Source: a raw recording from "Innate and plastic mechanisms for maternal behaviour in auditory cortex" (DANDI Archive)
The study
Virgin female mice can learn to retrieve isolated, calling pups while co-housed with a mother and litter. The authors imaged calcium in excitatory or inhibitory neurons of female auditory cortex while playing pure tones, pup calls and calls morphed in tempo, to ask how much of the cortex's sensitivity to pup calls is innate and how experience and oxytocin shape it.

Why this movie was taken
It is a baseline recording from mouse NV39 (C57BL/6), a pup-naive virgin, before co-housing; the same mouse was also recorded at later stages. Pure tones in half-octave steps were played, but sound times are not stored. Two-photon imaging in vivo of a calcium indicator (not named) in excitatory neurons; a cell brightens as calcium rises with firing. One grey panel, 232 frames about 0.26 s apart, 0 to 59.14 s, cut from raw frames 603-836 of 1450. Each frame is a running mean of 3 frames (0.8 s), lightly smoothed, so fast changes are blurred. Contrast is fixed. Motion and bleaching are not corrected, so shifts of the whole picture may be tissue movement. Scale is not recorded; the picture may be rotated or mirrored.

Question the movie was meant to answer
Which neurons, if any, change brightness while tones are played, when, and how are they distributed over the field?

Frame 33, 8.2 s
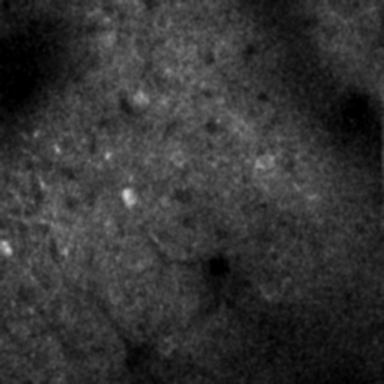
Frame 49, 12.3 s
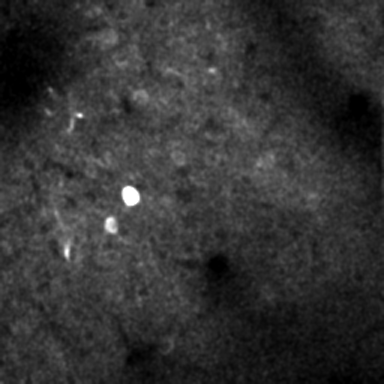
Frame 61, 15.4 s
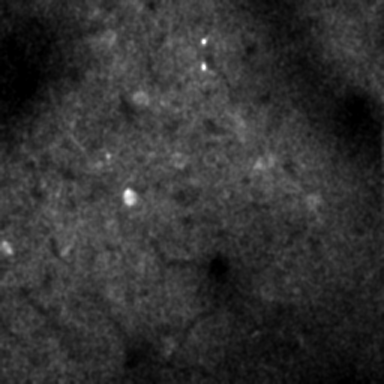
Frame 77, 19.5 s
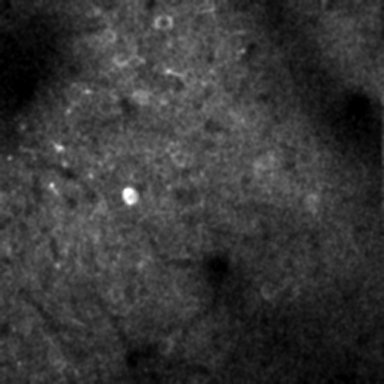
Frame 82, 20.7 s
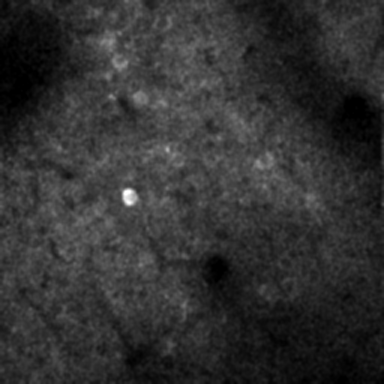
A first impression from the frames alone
One fixed neurite point is recruited again and again, often when wider groups light up. Frames: a spot in essentially the same place is bright at 8.2-10.0, 18.4-20.2, 38.4, 45.1-46.1 and 57.6 s, and faint or absent at most other sampled times. Several of these moments are the ones at which the notes record wider recruitment (19.5, 38.4, 45.6, 57.6 s). Known: calcium in boutons and thin dendrites can follow their own input or parent cell. Inference: this may be a varicosity or dendrite of a cell tied to population events, so it could report shared drive better than most somata. The notes link only two or three of its appearances.

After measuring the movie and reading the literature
One flashing nerve fibre, found again after co-housing
A tiny point in a mouse's auditory cortex flashes five times in a minute, each time near a wider rise in activity although it misses most such rises, and it belongs to a hooked structure, probably nerve fibre, that is seen again in one later recording of the same mouse.

Not tested: alignment with tones, and the full 1,450-frame recording, neither of which is available. Came out against: population coupling in the later session (p 0.15 and 0.25) and the idea of a special reporter.

The first reader's point is real. At x58, y149 it gives five separate transients in 59 s (z 5 to 13), with centroids agreeing within about 1.5 pixels; random positions rarely give so many. In three of the five events a thin arc leaves it and curves round a dark, cell-sized hole. In the two weak events, and at the 19.5 s peak, the arc is not clear, so another fibre could contribute. A neurite fits best; a soma rim is possible.

Field brightness far from the point rises at all five onsets, more than in any of 217 circular shifts, also without the 45 s burst. But the point answers 6 of 14 population peaks and is weak at the largest. It ranks 12th and 11th of 65 repeating regions on two measures, and 17 of those 65 are coupled too. Over all 14 peaks, larger ones go with larger point responses (rho 0.57); among the six answered they do not (rho -0.43). The point was picked because it matched, so p values are optimistic. It is an ordinary member, not an especially good readout.

In one later recording of this mouse, vessels and cell shadows align at 38 rows, -6 columns (r 0.84), and a point with the same hook lights up there. Whole-image matching alone is not convincing: bright blobs elsewhere and in another mouse reach 0.89. The arc alone, with the point masked, is: 0.67 there against at most 0.53 in 1,933 other candidates from three movies. This is one structure in one mouse. Three crossings, two strong, are too few to say that its coupling changed; in the main movie only 5 of 10 two-event subsets would have been significant.

Could processing have made this? The 3-frame running mean and smoothing blur flashes and lengthen them, but cannot make one place flash five times or draw the same hook in two files. Smoothing does make chance coincidence easier; circular shifts keep that property. The short excerpt limits events, and 0.8 s averaging forbids claims on order. Bleaching was not corrected; the flashes are brief returns to one baseline.

Nearest opened paper: tone-evoked transients in single boutons of auditory cortex (PMC5614559). What remains new is only this case and its persistence; cause and mechanism are untested. The source paper could not be opened.

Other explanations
1. Rim of a soma rather than a neurite (about 20-25%). For: the arc curves round a nucleus-sized hole. Against: partial arc with a much brighter point, same asymmetry in both sessions.
2. Chance alignment plus selection of this point because it matched (about 15% for the coupling). For: five events, few independent shifts, hand-picked, not significant later; correlation with active-pixel fraction only p 0.07. Against: 0 of 217 shifts, also without the 45 s event.
3. Lateral motion (<5%): trace correlates below 0.1 with shifts, centroids fixed. Axial motion not measured.
4. Neuropil bleed-through (<5%): ring-subtracted; the ring itself rises by a mean of 53 units, far less than the point.
5. Shared tone responses: not excluded; needs stimulus times.
6. A second overlapping neurite at 19.5 s: likely for that peak; possible in the two weak events, where the arc is not seen.
7. Re-finding is a chance match of a bright blob (<10%). For: the full-image match alone does not discriminate (0.92 at the place, 0.89 elsewhere and in another mouse). Against: arc-only control and landmark alignment.

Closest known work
Nearest opened: PMC5614559, two-photon calcium transients in single thalamocortical boutons of mouse auditory cortex during tones, mixed tuning among neighbours. Same: area, method, tiny structures. Differs: labelled thalamic axons, known tones, no test against population events. Left as new: only this individual case and its re-finding in a later session.
PMC7224697 (opened): cortical neurons differ in population coupling, citing Okun et al. 2015. Differs: model and cell-level visual cortex data.
PMC6974354 (opened): branches of one layer 5 cell light together (r = 0.92). Differs: sparse labelling, visual cortex.
PMC6664352 (opened): review; bouton and dendrite calcium follow spiking or back-propagation.
PMC12488484 (not opened, abstract only): corticostriatal boutons followed through motor learning. Differs: striatum, designed tracking.

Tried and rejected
My earlier statement 'r 0.91 against 0.50 elsewhere' was too favourable: it searched only one image nearby. Over all times the whole template reaches 0.89 elsewhere in that movie and 0.89 and 0.86 in two other mice. In a general re-finding test over 55 ROIs, the expected place beat every other place for only 7; the point tied (0.91 and 0.91), so that test does not support it. Masking the point and matching only the arc separates it: 0.67 at the expected place, against a maximum of 0.53 among 1,933 other candidates in three movies. The weaker 7.4 s flash there gives 0.55, just above that maximum.
A regular tone period: a bump near 3.8 s in the autocorrelation, but best spectral period 2.14 s, p 0.08; point phases scatter. No stimulus claim.
'Better reporter than most somata': not supported; somata were not analysed as a separate class.
Seed map: maximum 0.74 against 0.64 for the largest shifted control, but the pixel count above 0.55 (36) is inside the control range (up to 53). No claim of one cell.

